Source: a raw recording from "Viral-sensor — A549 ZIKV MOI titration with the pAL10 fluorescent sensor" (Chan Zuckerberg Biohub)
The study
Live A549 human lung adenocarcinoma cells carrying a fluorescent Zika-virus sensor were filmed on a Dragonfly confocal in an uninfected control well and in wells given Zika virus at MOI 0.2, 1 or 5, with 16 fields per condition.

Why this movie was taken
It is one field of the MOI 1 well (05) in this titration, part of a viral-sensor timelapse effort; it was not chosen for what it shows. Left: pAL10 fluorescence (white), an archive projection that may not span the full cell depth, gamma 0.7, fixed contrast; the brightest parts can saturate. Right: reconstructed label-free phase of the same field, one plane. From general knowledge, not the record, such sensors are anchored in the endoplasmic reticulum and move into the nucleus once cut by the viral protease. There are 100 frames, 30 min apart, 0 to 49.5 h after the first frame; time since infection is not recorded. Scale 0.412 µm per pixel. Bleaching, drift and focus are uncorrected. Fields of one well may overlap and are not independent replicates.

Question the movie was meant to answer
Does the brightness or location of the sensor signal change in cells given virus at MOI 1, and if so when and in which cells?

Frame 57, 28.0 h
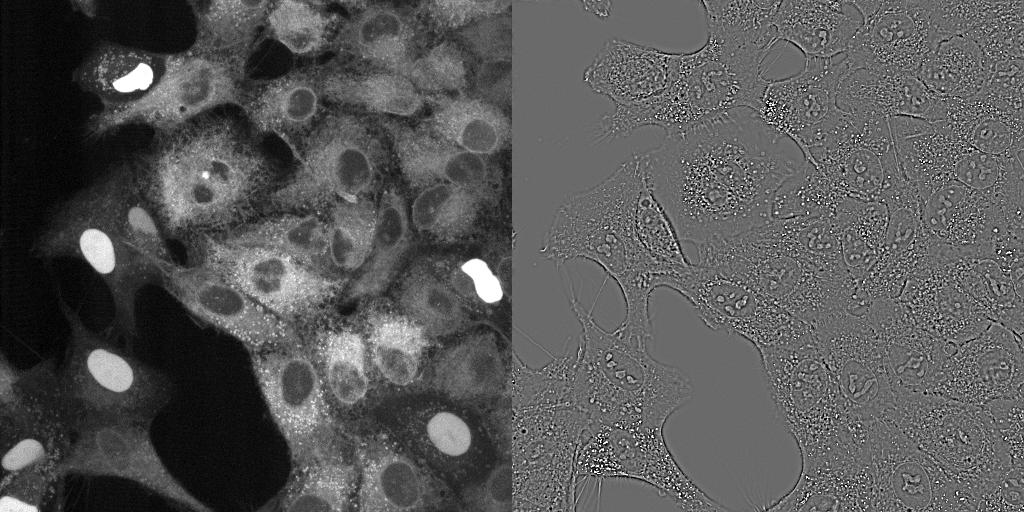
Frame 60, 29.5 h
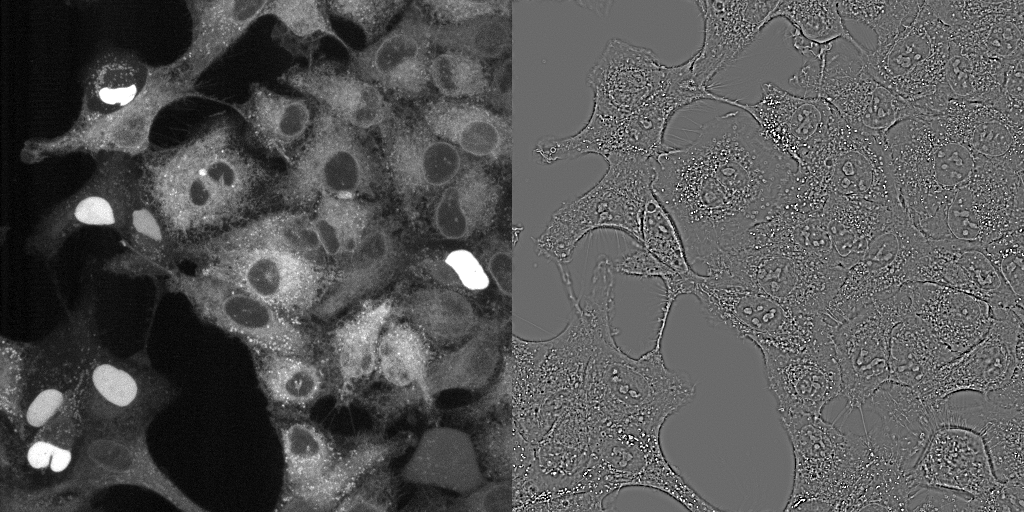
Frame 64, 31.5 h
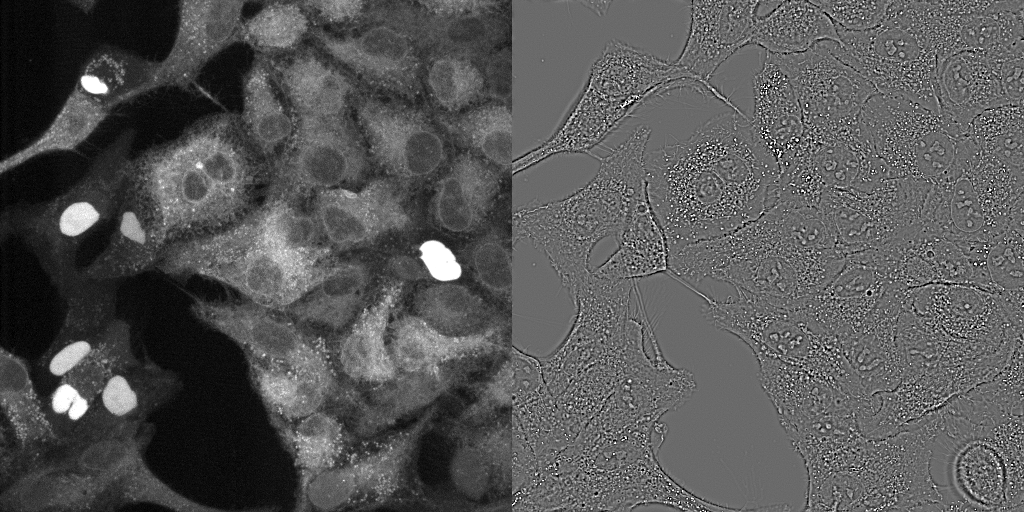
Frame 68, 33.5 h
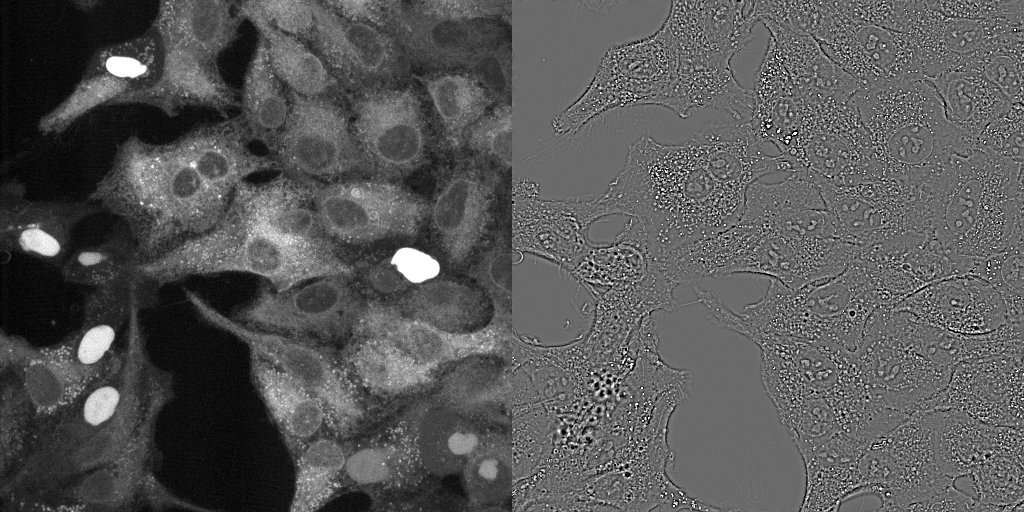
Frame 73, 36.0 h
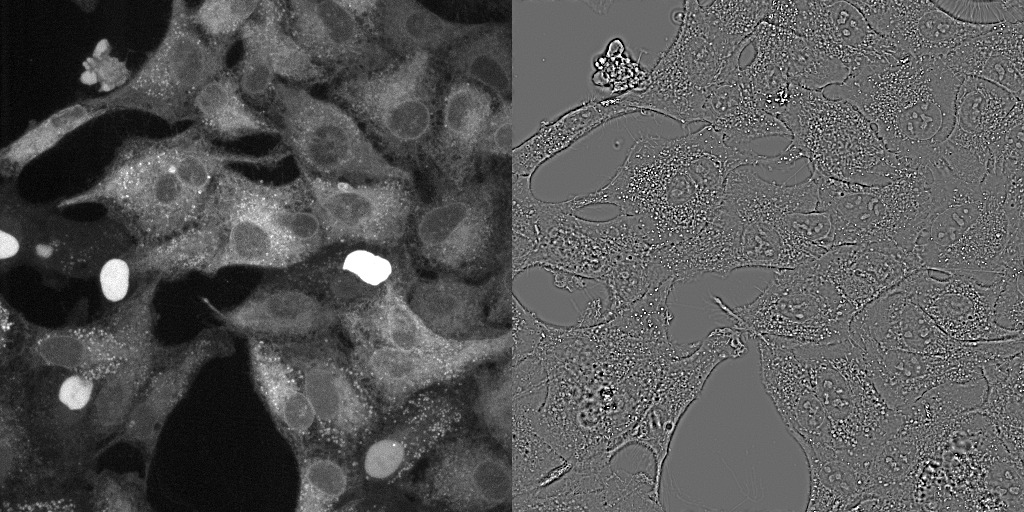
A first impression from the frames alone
A responding cell disperses cut sensor for a slow mitosis, refills both daughter nuclei, and both daughters die. Seen: the filled nucleus loses its signal to the whole cell between 28.0 and 28.5 h. The cell is a tall sphere by 31.0–31.5 h, two cells with filled nuclei are present by 33.0 h, and both collapse at about 35–35.5 h. Uncut neighbours take about an hour or less. Established: a soluble nuclear protein disperses when the envelope opens and can be re-imported afterwards. Inference: infection may prolong mitosis and make the products fragile. The signal disperses well before the cell is clearly round, so early envelope leakage before mitosis is also possible.

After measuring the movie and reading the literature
One Zika-sensor-positive cell divides slowly; daughters die
In a Zika-treated culture, one of two dividing lung cancer cells whose infection sensor had lit the nucleus took about 4 hours from nuclear opening to two cells and lost both daughters about 3 hours later, while the other took about 1 hour and its daughters were still present 7 hours later; whether infection caused the delay or the deaths was not tested.

The described sequence is real, in one cell. Two limits come first: only two sensor-positive divisions were found, one slow and one normal, and neither the cause of the delay nor of the deaths could be tested.

The slow cell's nucleus holds cut sensor from about 15 h. Between 28.0 and 28.5 h the signal spreads evenly: the nucleus falls from 0.51 to a uniform 0.17 and the roughly outlined total changes by about 6%. Nucleoli and nuclear outline vanish from phase in the same interval. The cell retracts, is tall and round from 30.0 to 31.5 h, and is two cells with faint nuclei at 32.5 h. Both small, indented nuclei brighten; one daughter disintegrates by 35.0 h, the other by 35.5 h.

Envelope breakdown followed by re-import explains this. The other responder also disperses its signal one frame before rounding. Early leakage remains possible because no dark chromosome plate is seen in the slow cell.

Its duration was 4.0 h, against 1.0 h in the other responder and about 0.5-1.0 h in 9 readable uninfected and 5 uncut divisions. Delay therefore appears in 1 of 2 responders and cannot be called a property of responders. My control detector favours short round stages, scoring was unblinded, and an uncut cell in this field was round for about 8 h.

The other responder's daughters were present about 7 h later, with lobed nuclei. The slow cell's daughters died about 20 h after filling; two non-dividing responders collapsed at about 22.5 and 25 h, one bright nucleus was lost sooner, and two tracks lasted 27 and 32 h. Infection age may explain the deaths.

Could processing have made it? The projection may not span a tall cell, and gamma and saturation distort intensity, so a dim plate or part of the signal could be hidden while the cell is round. They cannot produce two new filled nuclei or the debris, which phase shows independently. Nothing here was averaged, every frame was used, and there were no repeated frames. The 30-min interval cannot turn 1 h into 4 h.

The record has no paper and reports none of this. Abnormal mitoses and progeny death after division were already filmed in Zika-infected neural progenitors (PMC5180086). What is left is one timed A549 example. Testing needs many responder divisions across fields, a chromatin marker, and survival compared with non-dividing responders of equal response age.

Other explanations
1. Envelope leakage before mitosis, then normal mitosis: the flat 1.5 h (frames 58-60) and the missing chromosome plate allow it. Against: nucleoli and nuclear outline go in the same interval as the signal; even so the round stage alone lasted 4 frames, 61-64, against 1-2 in others. About 10%.
2. Slow mitosis by chance, light stress, or chromosome errors of A549 unrelated to infection: 1 of 2 responders was normal, and an uncut cell in this field stayed round about 8 h and respread binucleate (its own infection state is unknown). About 55%.
3. Daughters died from infection age rather than division: they died about 20 h after filling; two non-dividing responders collapsed about 22.5 and 25 h after filling (the first was joined by eye across tracking gaps). Against a fixed clock: another bright nucleus was lost about 4 h after it was first tracked near the frame edge, and two tracks lasted 27 and 32 h. The near-simultaneous loss of the sisters fits shared infection age or shared division damage. About 55%; shared damage or chance takes the rest.
4. Tracking error or overlapping neighbour: every frame was viewed. About 3%.
5. Dispersal was death: excluded, since two nuclei re-formed and refilled.

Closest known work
Nearest, opened: PMC5180086 (passages). Live H2B-mCherry imaging of Zika-infected human neural progenitors, every 10 min, at least 500 mitoses per condition: multipolar and lagging divisions, micronuclei, death of progeny after division; Fig. 6D caption 'bipolar cell division followed by death in interphase'. Same: Zika culture, division then progeny death, with mock. Differs: progenitors, chromatin marker; no mitotic duration in the passages read. Left as new: one A549 division timed with a protease sensor that marks the dividing cell as positive.
PMC5303270 (opened by keyword; abstract): extra centriolar foci and spindle mispositioning with Zika; duration terms matched only references.
PMC12336820 (opened by keyword): GFP-NLS freed from an ER anchor by orthoflavivirus protease; same sensor logic, no mitosis passage matched.
PMC9640912 (opened by keyword): dengue ER reporter; no match for mitosis, division or cell death.
Abstracts only: PMC7354628 (NS2B3 and nucleoporins); PMC6120658, PMC4044692 (prolonged mitosis and death).

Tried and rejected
Screen of bright-nucleus track ends: most losses were deaths, migration or tracker jumps. It recovered the slow cell (its track ends at frame 57) but not the fast responder, which I found by eye, so it misses weak responders and its zero in three other movies is weak evidence. An apparent loss in other2 at frames 42-43 was a moving nucleus; split bright nuclei in other2 were misshapen interphase nuclei already. Automatic rounding detection gave many debris hits; divisions were then scored by eye, unblinded. The second detector subtracts a 13-frame running median, so it favours short round stages and could miss very long control mitoses. Automatic masks merged the fast responder's daughters and were not used. Two MOI 1 fields and one control field were not opened (limit).

